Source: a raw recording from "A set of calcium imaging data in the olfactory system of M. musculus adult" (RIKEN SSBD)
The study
Two-photon GCaMP imaging in living adult mice, at several levels of the olfactory system (sensory neuron cell bodies, their axon terminals in bulb glomeruli, mitral/tufted cell dendrites and cell bodies). It compares activity during nasal airflow (natural breathing, artificial sniffing or continuous flow) and during odors at several dilutions.

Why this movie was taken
It is one of a series of short scans of the dorsal bulb of an anesthetized mouse, showing GCaMP3 in mitral/tufted cell dendrites in glomeruli, with no odor listed. The file name points to a Figure 2D; the airflow condition is not stated, and sniff times are unknown. Both panels show the same 509 x 56 µm strip (0.66 µm per pixel). Top: fluorescence in gray, fixed contrast, lightly smoothed. Bottom: dF/F against the mean of the whole movie, not a resting baseline, with a 5 µm blur: black no change, red +12%, yellow +32%, white +60% or more, blue -10%, cyan -20%. 120 frames, 0.061 s apart, 0.0 to 7.3 s. Detector offset is not subtracted, and motion and bleaching are not corrected, so tissue shifts or slow drift can look like signal. No glomerulus is labelled.

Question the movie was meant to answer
Without a listed odor, does fluorescence in the mitral/tufted dendrites change over these seconds, and if so where and with what timing?

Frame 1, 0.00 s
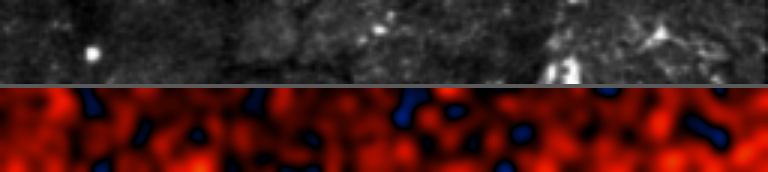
Mitral and tufted cells, the output neurons of the olfactory bulb, each send an apical dendrite into one glomerulus, where its tuft receives glutamate from sensory axons that share one odorant receptor. Periglomerular and short-axon cells shape that input. Depolarization lets calcium into the tufts, and GCaMP3 brightens, following spiking with a lag and a decay of a few hundred milliseconds. In other work, sensory neurons also respond to the mechanical force of airflow, so breathing alone can drive some glomeruli at particular sniff phases. With no odor listed, this scan asks whether such activity reaches the dendrites. At about 16 frames per second, it can follow sniff-paced swells but not single spikes.

The 509 µm strip is long enough to cross several glomeruli. Most of the neuropil is dim, with fine, textured processes densest toward one end and darker gaps that may be glomerular borders or vessels. The few very bright compact spots may be somata or thick dendrites, but resting brightness reflects indicator content as well as calcium. Fluorescence sits modestly above the movie mean almost everywhere, broken by small patches below it. No glomerulus-sized domain stands out, so this is probably noise on a slight global elevation, from shared activity, early bleaching or movement; one frame cannot tell which.

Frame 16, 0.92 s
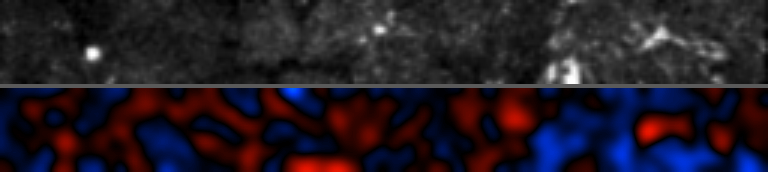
The mitral/tufted dendrites in the process-rich end of the strip rise and fall together, as expected of tufts sharing sensory input. Averaged over this roughly 150 µm stretch, fluorescence is 9% above its mean at 0.06 s, 4% below at 0.31 s, 8% above at 0.43 s, 3% below at 0.61 s, 9% above at 0.74 s and below again by 0.92 s. Mouse glomeruli have a median diameter near 78 µm (PMC12686850), so more than one probably takes part. The swing stops near the edge of the denser neuropil, arguing against a change in laser power.

The highs come every 0.3 to 0.37 s, within the 2 to 4 breaths per second of anesthetized rodents (PMC7378796), though sniff times are unknown. The fall after 0.74 s does not exclude calcium: GCaMP3 lets go of calcium with a half-time near 0.13 s at 37 °C (PMC4630588), so tufts sitting about a fifth above rest could dim this much in 0.18 s. Breathing movement remains the alternative. The bright branched process stays above its mean in the dips, from its own calcium or a slow shift.

The strip-wide starting elevation mostly fades by 0.31 s, leaving 1 to 2%; bleaching at the start of the scan probably contributes.

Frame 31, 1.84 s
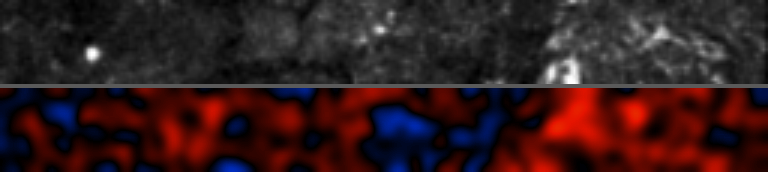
The mitral/tufted tufts in the process-rich end keep cycling together, so the earlier swing was part of a repeating rhythm. This neuropil is high at 1.10, 1.47 and 1.84 s, 5 to 7% above its mean, and low at 0.98, 1.29 to 1.35 and 1.66 s, 2 to 5% below. The spacing is a steady 0.31 to 0.37 s, within the breathing range of an anesthetized mouse.

Airflow-driven input could pace this, and so could breathing movement. The bright branched process does not separate them: it drifts down from well above its mean, and at 1.66 s it dips with the neuropil rather than against it. A slow change in its brightness, from its own calcium or from focus, therefore lies on top of the rhythm. The 1.10 s rise spills only weakly, about 3%, past the dense neuropil.

Mid-strip neuropil is highest at 1.16 to 1.23 s, one to two frames after this end. The rise is strongest over about 40 µm beside the compact structure, on its side away from the process-rich end: a later input phase in another glomerulus, or uneven tissue motion.

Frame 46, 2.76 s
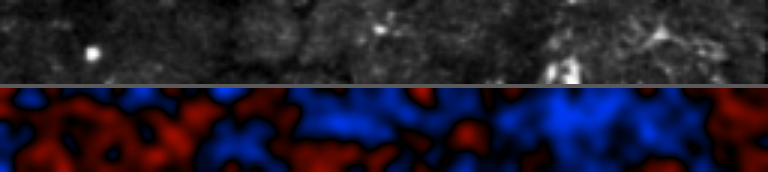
The tufts in the process-rich end keep their rhythm. This neuropil is about 6% below its mean at 2.02, 2.33 and 2.70 s and 4 to 5% above at 2.15 and 2.51 s, so each cycle again takes about 0.35 s. The first fall, from 1.84 s, takes about 0.18 s, not too fast for GCaMP3 leaving tufts well above rest.

The bright branched process sits at or below its mean through almost all of this stretch, and is lowest at 2.70 s, when its surround is low too. It looks opposed to the neuropil at 2.15, 2.45 and 2.58 s only because its slow decline is longer than a cycle. That decline could be falling calcium in one neuron or a gradual focus shift, but it is not a counter-swing. A heartbeat is a poor source for the rhythm, since mouse hearts normally beat faster than this; breathing fits better, through airflow or movement.

A roughly 40 µm patch of dim neuropil toward the opposite end rises at 2.58 s, one frame after the process-rich high, and weakens by 2.76 s. It could be another glomerulus responding, but its low baseline exaggerates noise.

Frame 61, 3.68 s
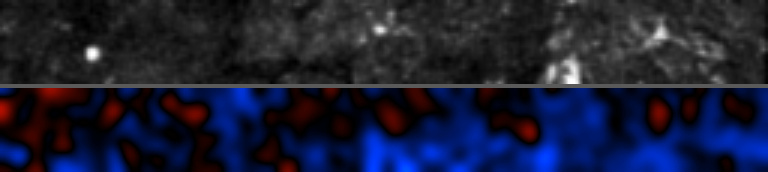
The tufts in the process-rich end keep alternating together: 4 to 6% above their mean at 2.82 to 2.88, 3.19 and 3.56 s, about 5% below at 3.07 and 3.37 s, and falling again by 3.68 s. The fall after 3.56 s is within reach of GCaMP3 clearance if the tufts never return to rest. The junction of the bright branched process climbs slowly to about 12% above its mean at 3.25 s and fades by 3.68 s. That rise outlasts a cycle, so it is separate from the rhythm: slow calcium in one neuron, or a gradual focus change. The swing stops abruptly where the dense neuropil begins, as a glomerular response would.

The dim neuropil toward the opposite end rises a second time, about 5% over 50 to 60 µm from 2.82 to 3.01 s, and is nearly gone by 3.07 s. Both of its rises follow a process-rich high by about one frame, so this may be a glomerulus joining on two successive breaths.

Beside the mid-strip compact structure, a small process stays up to 10% bright from 2.88 to 3.19 s. Then about 55 µm of neuropil on the structure's other side rises about 6% at 3.25 to 3.31 s, trailing the 3.19 s high as it did near 1.2 s.

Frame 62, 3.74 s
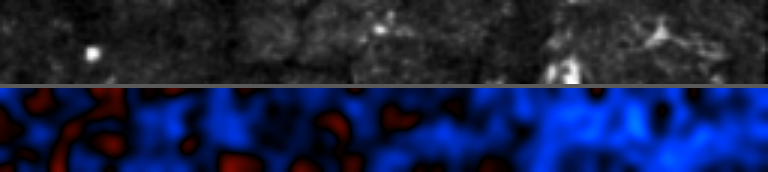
The mitral/tufted tufts in the process-rich end are still on the falling side of their swing, so the low I noted at 3.68 s was not yet its bottom. In one 0.06 s frame, this roughly 150 µm of neuropil goes from about 3% to 7% below its mean, with the deepest patches past 10%. The rest of the strip averages only about 2% low.

The fall since 3.56 s totals about 13% in 0.18 s. GCaMP3 could do that if input stops while the tufts sit roughly a fifth above rest, so speed alone does not point to movement. More than nine-tenths of the neuropil is below its mean, and the branched process falls with it: its junction slips from about 2% above to 3% below, and one arm reaches 10% below. Such a one-sided change suits fading calcium better than tissue moving through focus, which should brighten some structures while dimming others. Its arms stand out mainly because the surround is darker. The low need not mean inhibition, because the reference is the movie mean, which includes the highs.

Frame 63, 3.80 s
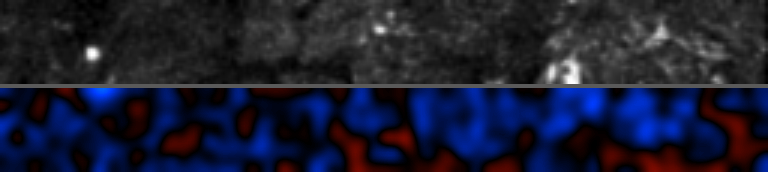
The mitral/tufted tufts in the process-rich end have turned from the low at 3.74 s and are starting to brighten, but not uniformly. Within one 0.06 s frame, neuropil along one long edge of the strip climbs from 7% below its mean to about 1% above, and the far end returns to its mean. The opposite side is still about 4% below.

A fresh burst of glutamate input could start a GCaMP3 rise this quickly. The unevenness between the long edges is what a single shared rise would look like if lines scanned later in the frame catch more of it. The far end's lead runs along the scan lines, so line timing does not explain it; those tufts may be driven slightly earlier.

The junction of the branched process slips further, to about 6% below its mean, turning up later than its surround. That single lagging frame could be its own slower calcium or a small focus change.

Elsewhere only small patches reshuffle, so no separate glomerular response is evident.

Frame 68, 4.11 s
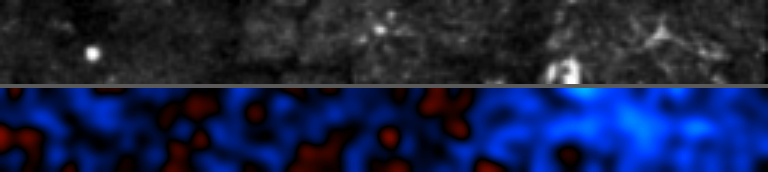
The tufts in the process-rich end complete another full swing. This neuropil rises to 4 to 5% above its mean at 3.86 and 3.93 s, returns to it at 3.99 s, then sinks to 6% below at 4.05 s and 8% below at 4.11 s. The lows at 3.74 and 4.11 s are about 0.37 s apart, which again suits breathing. The long edge that rose first also falls first, as expected if its lines are scanned later in each frame.

The branched process follows the same course on a lower footing: its junction climbs from 4% below its mean to about its mean at 3.93 s, then falls to 11% below at 4.11 s with its surround. Shared direction favours common calcium input, or a common loss of light, over structures exchanging focus.

Mid-strip neuropil rises by 3.93 s and stays raised at 3.99 s as the other end falls, over roughly 40 µm beside the compact structure. The delay repeats the one near 1.2 s and suits a later sniff phase in another glomerulus, though uneven tissue motion remains possible.

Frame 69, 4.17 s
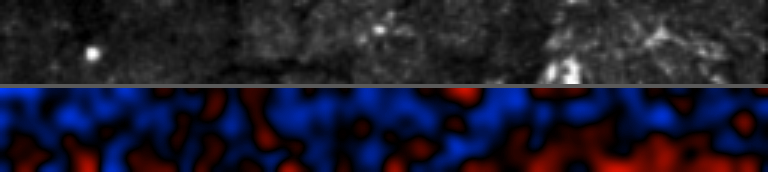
The mitral/tufted tufts in the process-rich end have turned upward again, one frame after their low, repeating the upturn at 3.80 s about 0.37 s later. Their neuropil gains about 8% in 0.06 s, back to its mean overall: one long edge reaches about 4% above, while the opposite side is still about 2% below. Both sides probably share one rise, caught later on the lines scanned last.

A new volley of sensory glutamate could start a GCaMP3 rise this fast, and its regular return suits breathing. Movement would follow the same rhythm, but the branched process rises too, from 11% to about 5% below its mean, instead of dimming as the fine neuropil around it brightens. It looks less distinct mainly because that neuropil is clearer. The rest of the strip only reshuffles small patches, and the mid-strip rise of 3.99 s has not persisted.

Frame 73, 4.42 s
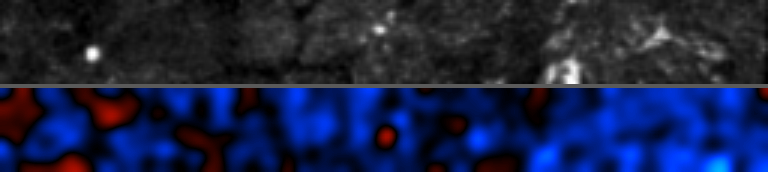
The tufts in the process-rich end complete another swing: their neuropil is 3 to 4% above its mean at 4.23 and 4.29 s, 3% below at 4.36 s and 6% below by 4.42 s, with nearly all of it low. Lows at 4.11 and 4.42 s put this cycle near 0.3 s, one sampling step from the last, so breathing remains a good fit. A fall of about 9% within 0.12 s is steep but possible for GCaMP3 in tufts held well above rest.

The branched process stays near or below its mean throughout, its junction peaking at only 1% above at 4.29 s. It changes less than the fine neuropil around it, and not consistently against it, so it gives little support to tissue moving through focus.

Mid-strip neuropil stays near its mean at 4.29 s and falls along with the other end by 4.36 s, so no separate later peak stands out in this cycle. The strip outside the process-rich end is about 2% low at 4.36 and 4.42 s, hinting at a shared dimming beneath the local swing.

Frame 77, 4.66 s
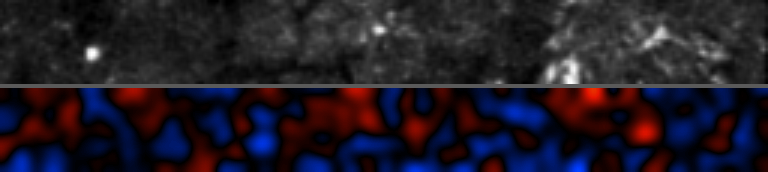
The mitral/tufted tufts in the process-rich end climb out of their low and begin another fall. At 4.48 s one long edge and the far end are already at or just above their mean while the opposite side is 6% below; the whole neuropil averages 2% above at 4.54 s, 4% above at 4.60 s, and is back at its mean by 4.66 s. The edge that led is by then slightly low while the opposite side is slightly high, again in the order expected if its lines are scanned later.

One arm of the branched process does more than its surround: it is 4% above its mean at 4.48 s, 10% at 4.60 s and 7% at 4.66 s, while the junction moves only from about 3% below to 3% above. A slow calcium signal in that dendrite would suit this, though a local focus change could brighten one arm. The junction rises with the neuropil, so the cycle itself again shows no opposition.

Mid-strip neuropil beside the compact structure is weakly raised at 4.60 and 4.66 s, so a slight lag returns. The strip-wide dimming has mostly reversed, so it was not the slow bleaching I had in mind for lasting loss.

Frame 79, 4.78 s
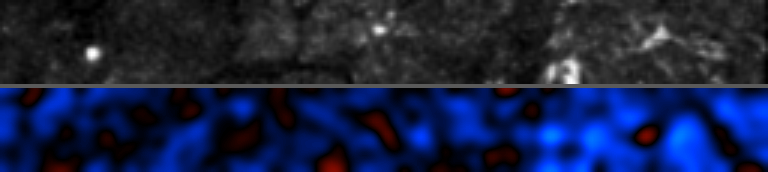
The mitral/tufted tufts in the process-rich end finish falling together into another low. Their neuropil averages 4% below its mean at 4.72 s and 6% below at 4.78 s, about 0.37 s after the 4.42 s low, so the breathing-like rhythm holds. A drop of about 10% since 4.60 s, spread over 0.18 s, is compatible with GCaMP3 losing calcium between breaths.

A weaker dimming accompanies it: most of the remaining strip is about 3% low by 4.78 s, as at 4.42 s. The compact bright structure at mid-strip stays slightly above its mean and the one at the opposite end stays within about 2% of it, arguing against a laser change. Lost diffuse light from shifting tissue, or a changing detector background, would mainly affect dim neuropil; widely shared calcium decay is less likely.

One arm of the branched process is still 2% above its mean at 4.78 s while its surround sinks, but it has fallen from 10% in step with the neuropil. It therefore looks like a slow elevation with the rhythm riding on it: an active dendrite, or an arm lying better in focus.

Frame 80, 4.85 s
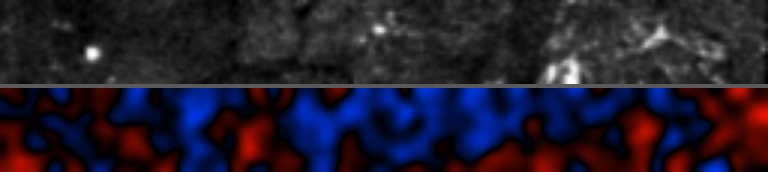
The mitral/tufted tufts in the process-rich end begin recovering within one frame of their low, as they did at 3.80, 4.17 and 4.48 s. Their neuropil climbs from about 6% below its mean back to it: the far end reaches 5% above and the usual long edge 1% above, while the opposite side stays about 1% below. New glutamate input could start this rise. The repeated edge-first order fits later-scanned lines catching a shared upturn, but the far end's lead lies along the scan lines, so those tufts may truly rise earlier.

Mid-strip neuropil stays 3 to 4% low while both ends recover. The dimming at 4.78 s therefore does not lift everywhere at once, which suits a later sniff phase there or uneven tissue motion.

One arm of the branched process is back to about 7% above its mean. It has now been raised since 4.48 s, through a full cycle, rising and falling with the neuropil on top of that elevation. Slow GCaMP3 decay in an active dendrite could do this, as could a local focus shift.

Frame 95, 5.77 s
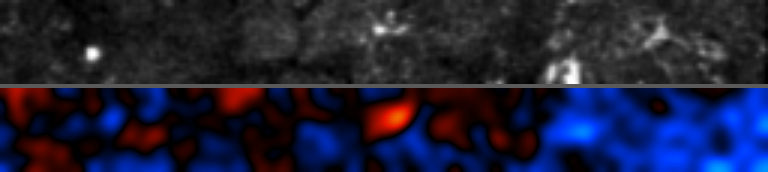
A small group of processes at mid-strip now does something separate from the tufts in the process-rich end. Beside the compact bright structure, fine processes brighten by 5.34 s, reach about 12% above their mean at 5.46 s and stay 8 to 14% high through 5.77 s, over a patch about 25 µm wide. The rise lasts through a low, a partial high and another low at the other end, so it does not follow that rhythm. It lies where a smaller rise appeared at 2.88 to 3.19 s, so the site is repeatedly active or repeatedly comes into focus. A GCaMP3 transient in one or a few dendrites could rise and last like this. However, new process detail also becomes visible, so a slow local focus shift remains possible.

The process-rich tufts keep cycling: high at 4.91 and 5.28 s, 4 to 5% above their mean, only 2% above at 5.58 s, and low at 5.09, 5.46 and 5.77 s, 4 to 6% below. The raised arm of the branched process is back near its mean by 5.03 s and 8% below at 5.46 s with its neighbours, so its elevation lasted about half a second.

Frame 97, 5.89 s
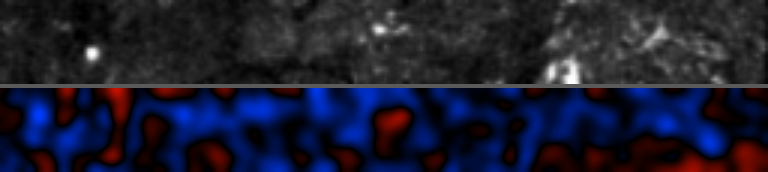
The mitral/tufted tufts in the process-rich end stay low through 5.83 s, about 6% below their mean, then begin recovering at 5.89 s. The usual long edge and far end again lead, about 1% above their mean while the opposite side is 2% below. Fresh glutamate input could start this upturn. The junction of the branched process stays 6 to 8% below its mean, part of a slow decline since about 5.5 s rather than a dip answering the neuropil's rise.

The mid-strip processes hold their separate rise, about 13% above their mean, through 5.83 s, then drop to about 5% in one frame. Lasting about half a second suits a GCaMP3 transient better than noise, but the abrupt drop is quick for indicator decay alone. Much of the strip outside the recovering edge dims by 1 to 2% at the same moment, so only a small part of this fade is shared; a sudden small movement of these processes could supply the rest.

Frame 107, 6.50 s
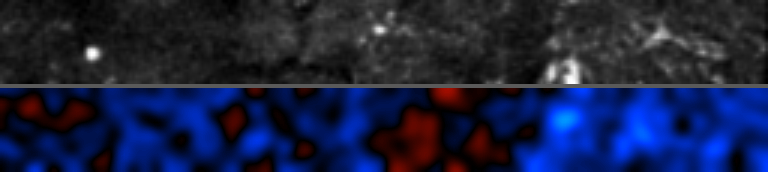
The mitral/tufted tufts in the process-rich end run through two more swings, with highs at 5.95 and 6.32 s, 5% and 3% above their mean, and lows at 6.13 and 6.50 s, both about 6% below. The spacing of about 0.37 s still suits breathing. At 6.50 s nearly all of this neuropil is low, ending sharply at its border. It takes 0.18 s to fall there from the 6.32 s high, which GCaMP3 can follow.

The branched process does not answer this swing. Its junction is at its mean at 5.95 s, then stays 5 to 11% below it through both phases, including the 6.50 s low. It therefore looks dark inside bright neuropil at 6.32 s because of a slow decline, from falling calcium or drifting focus.

The separate mid-strip patch is only about 5% bright at 5.95 s and gone by 6.01 s, when most of the strip is slightly raised, so its earlier fade was not just shared dimming, and a calcium transient remains possible. Mid-strip neuropil nearer the process-rich end is weakly raised, by 1 to 2%, at 6.01 and 6.07 s as the other end falls, repeating the lag, from later input or uneven motion.

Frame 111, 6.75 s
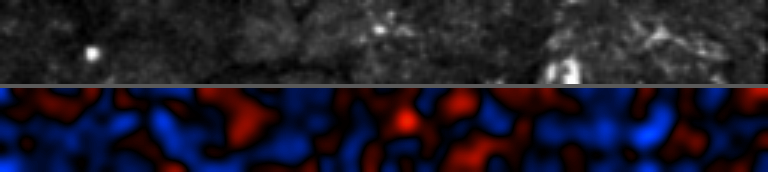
The mitral/tufted tufts in the process-rich end complete another rise and start to fall. As before, one long edge and the far end recover first, 2% above their mean at 6.56 s while the opposite side is 3% below. The neuropil averages 5% above its mean at 6.63 s, 1% at 6.69 s and 2% below at 6.75 s. Highs at 6.32 and 6.63 s keep the breathing-like spacing, suiting airflow-paced input or movement.

The junction of the branched process brightens with this rise, from 10% below its mean to about 2% below at 6.63 s, and sinks to 8% below as the neuropil falls. It still looks dark in the high because its slow decline persists, but here it moves with the neuropil rather than against it.

At mid-strip, fine processes beside the compact bright structure are 9% high at 6.63 s, weaker at 6.69 s and about 10% high at 6.75 s while the other end falls. They lie several micrometres farther from the structure than the patch seen at 5.3 to 5.8 s, so a different process may be involved. This could be local calcium, but the patch is small and flickers.

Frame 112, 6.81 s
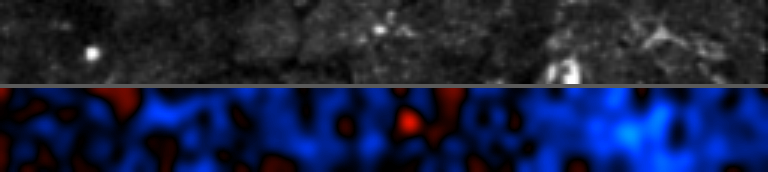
The mitral/tufted tufts in the process-rich end drop together into another low: their neuropil goes from about 2% to 7% below its mean in one frame, with the deepest patches past 10% and more than nine-tenths of it low. Coming about 0.3 s after the 6.50 s low, this keeps the breathing-like rhythm, although sniff times remain unknown. The branched process falls too, its junction from 8% to 12% below its mean. It stands out only because its surround is darker, so this is a shared fall, better explained by fading calcium or lost light than by structures exchanging focus.

A weaker dimming of about 2% spreads over most of the strip, as at 4.78 s. Such a sudden common loss suits motion or changing background light better than many glomeruli losing calcium at once.

Fine processes beside the mid-strip compact structure stay about 8% above their mean while neighbouring raised patches shrink or vanish. This suits local calcium in one or a few dendrites, though the area is only about 10 to 20 µm wide and a local focus shift remains possible.

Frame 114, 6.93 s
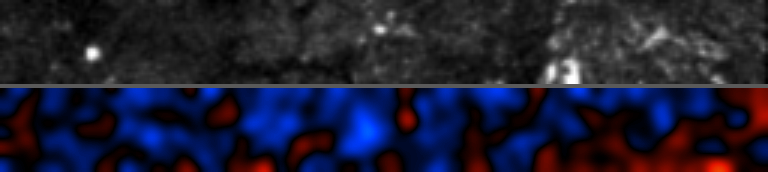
The mitral/tufted tufts in the process-rich end stay low for one more frame, then start another upswing. At 6.87 s their neuropil is still about 7% below its mean, with only the far end closer to it. By 6.93 s it averages its mean, the usual long edge about 3% above and the opposite side about 3% below. New glutamate input could start this rise, and the repeated edge-first order suits later-scanned lines catching a shared upturn. The junction of the branched process rises with it, from 12% to 5% below its mean, so it softens only in contrast, as the neuropil around it clears.

The rest of the strip stays 2 to 3% low, so the dimming at 6.81 s does not lift everywhere together; later mid-strip input or uneven tissue motion could explain that.

Fine processes beside the mid-strip compact structure remain raised by about 5% as nearby neuropil dims. A decaying calcium transient is possible, though its small size keeps this tentative.

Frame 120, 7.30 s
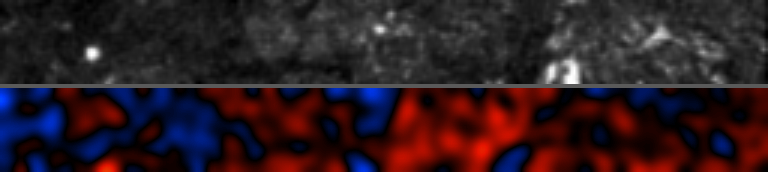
The mitral/tufted dendrites at mid-strip give the clearest candidate for a glomerular response so far. Neuropil about 65 µm wide at half its height, between the compact structure and the process-rich end, starts about 2% low at 6.93 s, rises to 4% above its mean at 6.99 s, 8% at 7.05 s and 7% at 7.12 s, with patches near 15%. It weakens to 3 to 4% at 7.18 and 7.24 s, then is 5% high at 7.30 s as the next upswing begins. This stands well clear of the background flicker, and a fast rise, slower decline and glomerular size suit GCaMP3 following a burst of sensory input. A single example and a possible local focus shift keep it tentative.

The process-rich tufts begin rising with it and peak at 6.99 s, 4% above their mean, but are just below it by 7.12 s, 4% below at 7.18 s and recovered by 7.30 s. Mid-strip therefore peaks about one frame later and lasts longer, which fits later or more prolonged input there. The branched process's junction has returned from its long decline and stays near its mean through both phases.

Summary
Mitral and tufted cells extend dendritic tufts into glomeruli, where sensory axons release glutamate; the resulting calcium entry brightens GCaMP3. Airflow alone can drive sensory neurons in other work (PMC7378796), so tufts may cycle with breathing.

Here, the roughly 150 µm of process-rich neuropil at one end swung together through 21 cycles, averaging about 5% above and below its mean. The period was 0.345 s with a spread of only 0.015 s, or 2.9 per second, within the anesthetized breathing range. The falls are not too fast for GCaMP3, whose half-time for releasing calcium is near 0.13 s at 37 °C (PMC4630588), if the tufts stay well above rest. Weaker swings at mid-strip trailed by about 35 to 80 ms.

Slower or local rises came on top: dim neuropil at the opposite end (2.5 to 3.0 s, following two successive highs), a few mid-strip processes (2.88 to 3.19 and 5.34 to 5.83 s), and glomerulus-sized mid-strip neuropil (6.99 to 7.30 s). The branched process drifted slowly up and down over one to two seconds. The strip-wide elevation at 0.00 s mostly faded by 0.31 s.

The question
Fluorescence does change without a listed odor. The main change is a clock-like rhythm of 2.9 per second in the process-rich end, ending at the dense neuropil's border. The 3.56 s high, 3.74 s low and 3.80 s upturn show it well, as do the 6.63 s high and 6.81 s low. Calcium in tufts driven by breathing is the better reading. Nearly every part of the neuropil brightens and dims in the same direction, bright compact structures barely change, sideways movement at this rhythm is under 0.1 µm, and delays differ between territories. Two of three sister scans of other sites show a similar rhythm, and a dim one shows none. Movement in depth is not fully excluded, and sniff times are unknown, so locking to airflow is unproven. The mid-strip rise at 6.99 to 7.30 s is well above noise but occurs once.

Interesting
1. The process-rich neuropil cycles while the bright branched process and the compact bodies beside it hardly do. The process seems to oppose the neuropil at times only because its own slow drift outlasts a cycle. Sensory input may reach many thin tuft branches on each breath while this neuron follows weakly. I am moderately confident. Recording a calcium-insensitive red marker with breathing, then closing the naris or blocking glutamate receptors, would separate input from motion.

2. Mid-strip neuropil follows the process-rich end by about 35 ms on the near side of the compact structure and 80 ms on the far side, in every third of the movie. Different glomeruli may be driven at different sniff phases, as airflow-driven input would predict. Confidence is moderate for the delay, low for its cause, since tissue can move unevenly. Longer recordings with measured airflow would test it.

3. Processes about 25 µm across beside the mid-strip compact structure stay raised for about 0.5 s, outlasting the rhythm, where a smaller rise had already occurred. One or a few dendrites may be active independently of their glomerulus. Confidence is low, since focus may drift. Sparse labelling with volumetric imaging would show whether one cell is responsible.

